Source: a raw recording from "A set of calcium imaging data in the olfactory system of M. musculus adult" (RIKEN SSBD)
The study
In vivo two-photon GCaMP imaging of the adult mouse olfactory system (sensory neurons, their axon terminals in glomeruli, and mitral/tufted cells), comparing activity during nasal airflow and during odors at several dilutions.

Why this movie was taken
It is one of many odor trials. A living, tracheotomized mouse expresses GCaMP3 (brighter when calcium rises) in mitral/tufted cells; the structures are inferred to be their dendrites in glomeruli. Odor: hexanoic acid, 1:100 (from the file name). Artificial sniffing, one cycle per 0.6 s (inferred). Stimulus times are not recorded; onset near 55 s is inferred from sampled trials of the series, and the end is unknown. Both panels show the same 509 x 509 µm field. Left: fluorescence. Right: dF/F against the mean of 48-53 s (black no change; red, yellow, white increases; blue, cyan decreases). 88 frames, 0.429 s apart, 3-frame running mean, 39.9-77.3 s of an 81 s recording. Single sniffs are not resolved, and flicker or banding may be aliasing. Motion and bleaching are uncorrected; detector offset is not subtracted.

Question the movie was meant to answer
Does mitral/tufted cell calcium change around odor delivery, and if so where, when and in which direction?

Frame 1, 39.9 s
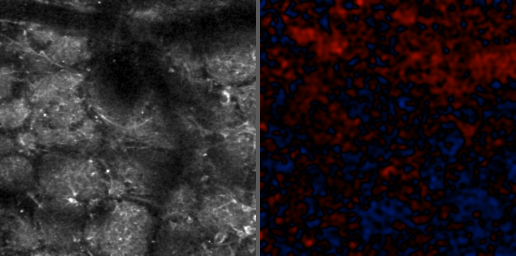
The mitral and tufted cells of this olfactory bulb are at rest between odors, with no glomerulus strongly active. Each rounded, mottled domain, roughly 70-130 µm across, is probably one glomerulus filled with their GCaMP3-bearing dendritic tufts. Thin bright processes between domains are likely dendrites, and the bright spots and small rings may be somata of labelled tufted cells. The dim seams probably hold unlabelled juxtaglomerular cells, while the broad dark band and patch are probably blood vessels and their shadows.

From other work, sensory neurons expressing the same odorant receptor converge on a glomerulus and release glutamate onto these tufts. Calcium enters through receptors and voltage-gated channels, while local interneurons shape and inhibit the output. Airflow alone can drive some of this input, so the resting state under artificial sniffing need not be silent. Hexanoic acid, expected about 15 s from now, will test which glomeruli are excited, suppressed or unaffected.

For now, dF/F is weak and patchy: slightly above the later reference around the vessel band and neighbouring glomeruli, slightly below it in some glomeruli farther away. The signal spreads across glomerular borders and the dark vessel region, which suggests slow drift or tissue motion more than glomerulus-specific firing, though sniff-linked activity could contribute.

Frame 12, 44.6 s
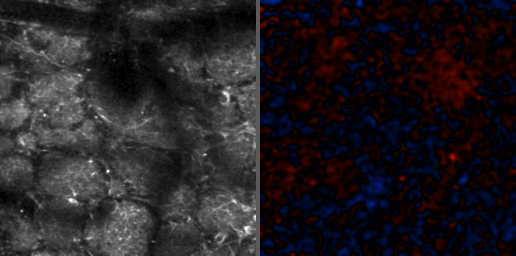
The mitral and tufted cells remain near rest, and no glomerulus switches on as a sharply bounded unit before the expected odor. The dips in farther glomeruli at 39.9 s vanish within about a second, and the broad rise around the vessel band roughly halves over the same time. A weak remainder lingers across the glomeruli on the vessel shadow's far side. This two-part fade fits a brief tissue movement or focus change on top of slower drift, although sniff-linked input could contribute.

One weak elevation stays almost undiminished to 44.6 s, outlasting the rest, in dim tissue between the vessel shadow and the glomerulus with the ring-shaped soma beside it. It may be ongoing airflow-driven or spontaneous calcium in deeper, out-of-focus tufts. Because baseline fluorescence is low there, a small change in vessel shadow or focus could look the same. A tiny spot that brightens in the last second could be a single active process, but a dimmer spot nearby makes a slight shift equally plausible. This restlessness is the background a hexanoic acid response must exceed.

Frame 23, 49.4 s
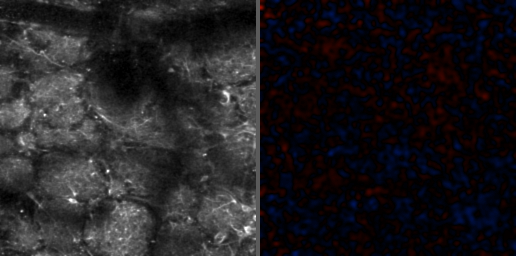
The mitral and tufted cells stay at baseline, with weak fluctuations that come and go and no sustained activation of any glomerulus. The brightest, rounded glomerulus rises slightly near 45.5 s, dips near 47.6 s and rises again near 48.5 s, while the smaller glomerulus beside it brightens briefly near 46.8 s. Because these changes roughly follow single glomeruli, some may be real calcium in their tufts, probably from airflow-driven or spontaneous input. Their apparent rhythm cannot be trusted, since sniffs are undersampled, and slight tissue movement could contribute.

The elevation beside the vessel shadow, which I described as outlasting the rest, largely fades by 45.5 s, as does the tiny bright spot, so neither reports sustained activity. The calm at 49.4 s does not show that the cells have quieted, because this frame lies inside the reference period. A hexanoic acid response should be stronger, or last longer, than these fluctuations.

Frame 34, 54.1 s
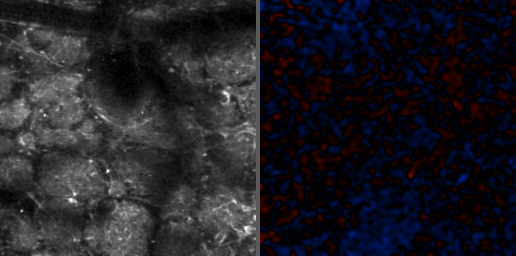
The mitral and tufted cells still show no odor response at 54.1 s, just before the expected onset. Weak fluctuations continue to pass through individual glomeruli. The filament-rich glomerulus is slightly below baseline at 49.4 s, rises near 51.9 s and largely loses that rise by 52.4 s. The brightest, rounded glomerulus dips near 52.4 s and again at 54.1 s, much as it did near 47.6 s.

Because these two glomeruli change at different moments, their tufts probably receive partly independent airflow-driven or spontaneous input, and local inhibition may contribute to the dips. The latest dip is no stronger than the earlier fluctuations, so it should not be read as hexanoic acid suppression. Tissue movement or a focus change remains possible, since the vessel-band region also dips at 54.1 s and a small cell body or process in the dim tissue near the filament-rich glomerulus fades.

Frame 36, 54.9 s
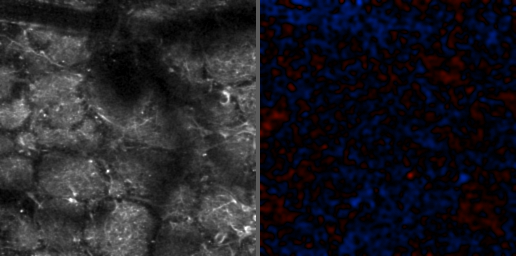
The mitral and tufted cells show several weak, local calcium rises as the expected odor onset arrives, but none is yet a clear hexanoic acid response. The filament-rich glomerulus rises at 54.5 s and stays slightly raised at 54.9 s, roughly following its own outline, while the small bright glomerulus at the field's edge joins in at 54.9 s. The brightest glomerulus partly recovers from its dip, which supports reading that dip as a passing fluctuation.

Synaptic input to particular tufts could explain this glomerular pattern, but the filament-rich glomerulus rose similarly near 51.9 s, so airflow-driven or spontaneous activity is enough for now. A leading edge of odor input is possible, especially as frame averaging can make an onset appear slightly early. Dim tissue beside the vessel shadow also brightens, and a tiny spot stays raised while the faded small structure stays dim; a small focus shift could contribute to these. Only a stronger or lasting rise would indicate odor drive.

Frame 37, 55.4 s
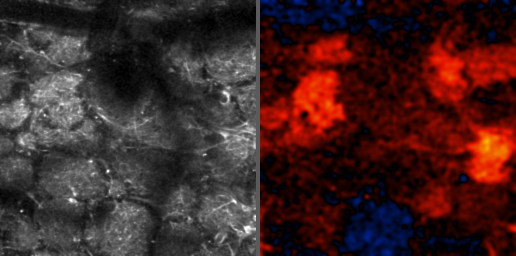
The mitral and tufted cells now respond, almost certainly to hexanoic acid, through a selective set of glomeruli. Within one frame step, calcium rises most in the glomerulus at the field's edge below the ring-shaped soma. It also rises in the large mottled glomerulus across the vessel shadow, the one above it, and two near the shadow's other side. The ring-soma region and the filament-rich glomerulus barely change. These sharp glomerular borders, with landmarks in place, fit odor-driven sensory input to particular tufts rather than movement. A faint process beside the strongest glomerulus also brightens, perhaps a dendrite of its cells.

The brightest, rounded glomerulus, already slightly low, instead falls further below baseline across its whole outline. Interglomerular inhibition could cause this, as could a fall in its own airflow-driven glutamate input, but it has dipped this far before, so suppression needs to persist. Scattered out-of-focus light may contribute to the weak, diffuse rise elsewhere.

The dim tissue beside the vessel shadow is now clearly active. Its flicker at 54.9 s was no larger than earlier ones, so the response cannot be dated before 55.4 s.

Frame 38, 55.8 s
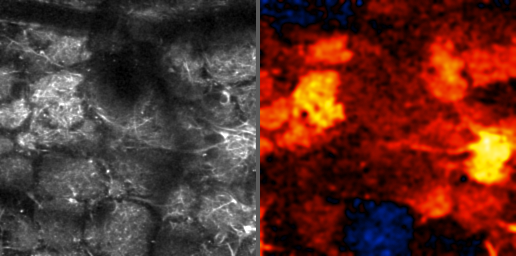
The mitral and tufted cells strengthen their response to hexanoic acid, and glomeruli differ in size and somewhat in timing. The strongest glomerulus and the large mottled one across the vessel shadow roughly double their rise. Because each frame averages three, a sudden jump in calcium would also climb this way, so their input need not still be building. The two near the shadow's other side keep climbing, but by a smaller proportion. The small glomerulus beside the filament-rich one climbs, and the filament-rich glomerulus itself now joins weakly, perhaps through weaker or later input.

Thin processes reaching the strongest glomerulus brighten along their length, strengthening the dendrite interpretation. Their calcium probably enters during spikes invading the dendrites, though the direction of spread is not resolved.

The brightest, rounded glomerulus stays below baseline within its own border while its neighbours rise. This favours an odor-linked decrease, though averaging makes consecutive frames overlap. Local interneurons may inhibit its cells, or its sensory drive may fall. In other work, suppressed mitral/tufted calcium was nearly always accompanied by reduced glutamate input (PMC8059884), so lateral inhibition should not be assumed.

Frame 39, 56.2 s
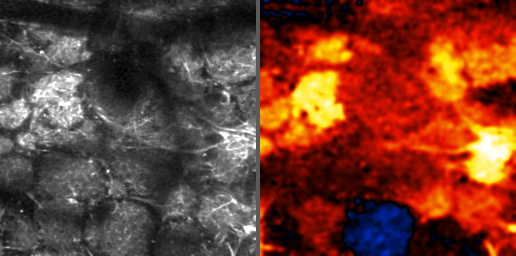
The mitral and tufted cells still gain calcium signal in all the responding glomeruli. The strongest and large mottled ones have risen by nearly equal amounts in each of the three frames since 54.9 s, which is what three-frame averaging makes of a sudden step. Their real rise may therefore have been nearly complete within about a frame interval, 0.4 s, as expected if many sensory axons fire together in the first odor-laden sniffs. The strongest glomerulus nears the top of the display scale, so further growth may be hidden. The two glomeruli on the shadow's far side rise less evenly, with a smaller step in the middle. Uneven input across sniffs could produce that, but undersampling leaves this a guess.

Within the elongated glomerulus beside the shadow, a central streak rises most while small spots stay low. Its tufts may be unequally driven or unequally in focus; the spots may be unlabelled cells or vessels. Processes entering the strongest glomerulus brighten further, consistent with continuing dendritic activity.

The rounded glomerulus remains below baseline within its border, strengthening the case for odor-linked suppression, while the ring-soma region still barely responds. The weak rise over the vessel shadow probably includes out-of-focus light.

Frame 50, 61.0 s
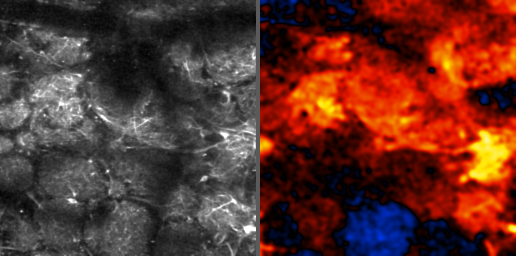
The mitral and tufted cells pass their peak near 57.1 s, then lose calcium at different rates in different glomeruli. The large mottled glomerulus and the one above it fall steadily to about half. The small one beside the filament-rich glomerulus peaks early, near 56.2 s, and by 58.8 s has lost almost half its rise, while the strongest declines more slowly. Receptor adaptation, growing inhibition or odor ending could each contribute; the end time is unknown.

Within the mottled glomerulus, one lower part slightly outlasts the rest. It may contain differently driven tufts, or be a second glomerulus pressed against it.

The dim domain beneath the vessel shadow instead keeps rising slightly as its neighbours fade, and its curved border and fibres sharpen. Scattered light from those neighbours should fade with them, so my out-of-focus explanation looks insufficient; slower, sustained local input is more likely, though drift could contribute.

The rounded glomerulus stays below baseline for the whole interval, so its suppression is sustained, unlike its earlier brief dips. The ring-soma region also dips weakly.

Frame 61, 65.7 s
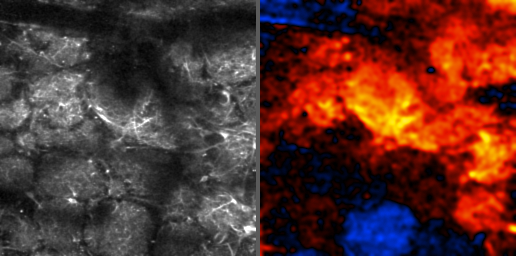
The mitral and tufted cells now shift their activity: the dim domain beneath the vessel shadow overtakes the early responders. It climbs to about 64.8 s, then levels off or eases by 65.7 s. Its fibres and the diffuse tufts between them rise together in the raw fluorescence, which favours calcium over a few structures coming into focus. Calcium also falls in the former strongest glomerulus and the mottled one, whose lower part still outlasts the rest, and most sharply in a small domain at the field's edge just below the mottled one.

This late growth is too slow to be GCaMP3 lag alone. In two repeat trials of this field the same domain peaked with its neighbours, so slowness is not a fixed property of its receptor. Slowly building input, prolonged local excitation, or released inhibition could each act in this trial; odor clearance could also reshape it, since its end is unknown.

Fluorescence drops along the vessel band's edge, suggesting slight drift or vessel widening. Either could alter the shadow, but neither readily explains such a bounded rise.

The rounded glomerulus stays below baseline about ten seconds after onset, so its suppression outlasts the peak excitation around it.

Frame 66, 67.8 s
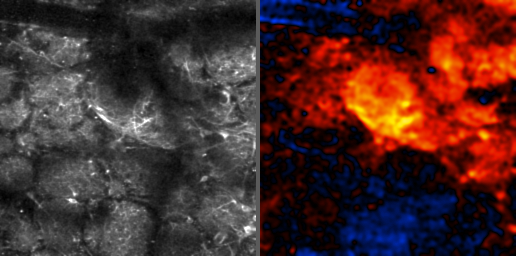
The mitral and tufted cells abruptly lose odor-evoked calcium in several glomeruli, and this is probably the response to hexanoic acid ending. Activity changes little until about 67.0 s. By 67.8 s the filament-rich glomerulus falls almost to baseline, the former strongest glomerulus drops steeply, and the lower part of the mottled one loses its lead.

Over the same second, the rounded glomerulus climbs partway back toward baseline. Opposite changes at the same moment argue against bleaching or a uniform brightness shift. They fit sensory input stopping, so that excitation decays and whatever held the rounded glomerulus down eases, although the odor's end is not recorded. Two repeat trials of this field show the same paired change at about this time, as a timed stimulus would produce. Tissue between the rounded and filament-rich glomeruli stays slightly below baseline, as before the drop, so its dip is not an undershoot set off now.

The dim domain beneath the vessel shadow hardly declines, and glomeruli on the shadow's far side also stay raised. If the odor has ended, their cells probably have persistent local excitation or slowly clearing input; otherwise, selective adaptation could explain the split.

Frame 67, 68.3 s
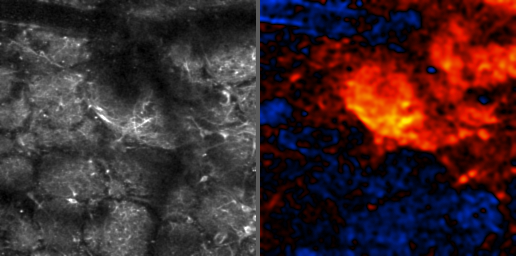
The mitral and tufted cells continue to shut down early responders, and some now fall below baseline. The former strongest glomerulus loses most of its remaining calcium in this single step, while the large mottled one fades almost to baseline. The filament-rich glomerulus undershoots across its outline, as does the small edge glomerulus beyond the mottled one. This fits loss of sensory drive exposing lingering inhibition, or airflow-driven input falling below its reference level. The vessel band also dips more broadly, so slow drift or bleaching may add to the shallow deficits, but not readily to such quick, bounded falls.

The rounded glomerulus rises a little further but is still slightly below baseline, so its suppression has mostly, not fully, lifted.

The dim domain beneath the vessel shadow now loses about a seventh of its rise, so part of its activity probably depended on the same drive, while most persists. On the far side, the elongated glomerulus drops by about a fifth and the bright edge one by less, so these two are starting to separate. Two small spots beside the former strongest glomerulus also stay raised as it empties; at least one is probably a small soma or process, where calcium may clear more slowly.

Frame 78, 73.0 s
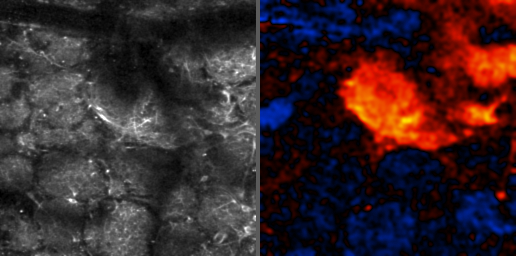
The mitral and tufted cells narrow their activity to a few persistent compartments. The dim domain beneath the vessel shadow dips with the early responders to 68.7 s, regains a little by about 71 s and then eases. The bright edge glomerulus on the shadow's far side holds its calcium, while the elongated one beside it fades largely by 70.0 s. Because neighbours under the same airflow diverge, persistence probably reflects glomerulus-specific receptor input or local excitation.

A fibrous patch below the ring-shaped soma, already moderately raised during the odor, dips at 68.7 s, rises again by 70.0 s and stays up, outlining short branches. Just below it, a small soma and its thin process brighten together from about 68.7 s, peak near 71 s and fade by 73.0 s. In two repeat trials the same soma also brightens after about 67 s, so this is probably one cell's repeatable activity around the odor's end rather than a chance flicker. Both also dim in raw fluorescence at the end, so a focus shift may contribute to the fading.

The rounded, filament-rich and small edge glomeruli stay below baseline, consistent with lingering inhibition or reduced airflow-driven input, although drift or bleaching could add to it.

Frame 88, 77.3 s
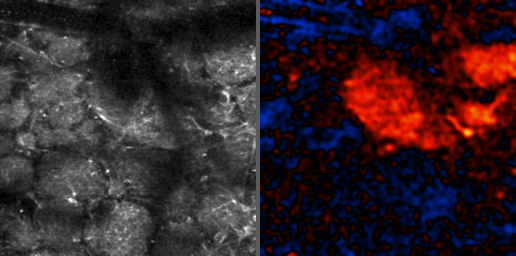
The mitral and tufted cells' activity wanes even in the persistent dim domain beneath the vessel shadow. Its elevation falls across the whole outline throughout this interval, somewhat faster after 75.2 s, but remains clear at 77.3 s. Slowly waning input or local excitation could explain this. Its curved fibres lose sharpness, but the diffuse tufts between them fade in step. In two repeat trials these fibres likewise sharpened while calcium was high and softened as it fell. Falling calcium is therefore likelier than a focus shift, though a small one cannot be excluded.

The small soma and its process brighten again from 76.0 s, so its late activity was not a single transient. It may be firing again, but returning focus could also contribute. The bright edge glomerulus stays raised, easing only at the end.

The rounded and filament-rich glomeruli stay below baseline for almost the whole interval and approach it only in the last frame, too briefly to call a recovery. The small edge glomerulus recovers partway over several seconds. Bleaching would not reverse like this; fading inhibition or returning airflow-driven input could.

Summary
In this olfactory bulb, mitral and tufted cells receive sensory input on dendritic tufts in glomeruli. From other work, each glomerulus collects axons sharing one odorant receptor, while local interneurons inhibit the output. From 39.9 to 54.9 s the tufts showed only weak, passing fluctuations. At 55.4 s calcium rose in selected glomeruli, presumably as hexanoic acid arrived; in the fastest, the rise may have taken only about one frame. The large mottled glomerulus and the one below the ring-shaped soma rose most, along with processes reaching the latter, while the rounded glomerulus fell below baseline. Excitation peaked near 57.1 s and then declined at different rates. The dim domain beneath the vessel shadow kept rising until about 64.8 s. Between 67.0 and 68.7 s several early responders dropped abruptly, the dim domain lost about a quarter of its rise, and the rounded glomerulus partly recovered, probably because sensory drive ended. Activity then narrowed to the dim domain, the bright edge glomerulus and a patch near the ring-shaped soma. By 77.3 s the dim domain was waning, and the rounded glomerulus neared baseline only in the last frame.

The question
The movie answers this partly: where and in which direction clearly, when only relative to an inferred onset. Calcium changes around the expected delivery, in both directions. The quiet frame at 54.1 s contrasts with 56.2 s, when many glomeruli are raised to different degrees and the rounded one is lowered within its own border. The frames from 55.4 to 57.1 s show onset and peak, 67.8 s the late shift and partial shutdown, and 77.3 s what persists. Two repeat trials of the same field show nearly the same map, the same suppressed glomerulus, and onset and shutdown at nearly the same times, so a timed stimulus is the best explanation. Without recorded stimulus times or a blank-air control, hexanoic acid is still not proved to cause every change, and sniff-by-sniff timing is unresolved.

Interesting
1. The rounded glomerulus falls below baseline from 55.4 s and recovers about halfway or more as its neighbours shut down near 68 s; two repeats show the same decrease. Interneurons may inhibit its mitral and tufted cells, or its airflow-driven input may fall. Other work found suppressed mitral/tufted calcium nearly always accompanied by reduced glutamate input (PMC8059884), which makes the second at least as likely. I am confident of the decrease, less so of the cause. Imaging glutamate or its sensory terminals, then blocking GABA receptors locally, would separate these.

2. The dim domain beneath the vessel shadow peaks about eight seconds after its neighbours and outlasts most of them, yet in two repeats it peaks with them and returns to baseline as they do. Slowness therefore belongs to this trial, not to a fixed receptor property; local excitation or inhibition may have differed. Its fibres and diffuse tufts change together, so I think calcium more likely than focus. More repeats with a calcium-insensitive second fluorophore and paired terminal imaging would test this.

3. A small soma and its process near the ring-shaped soma brighten together from about 68.7 to 71 s and again from 76.0 s, possibly rebound or delayed firing by one tufted cell. The same soma brightens near the shutdown in both repeats, so I have moderate confidence that it is real, but low confidence in the mechanism. Targeted recording with recorded odor timing would decide.

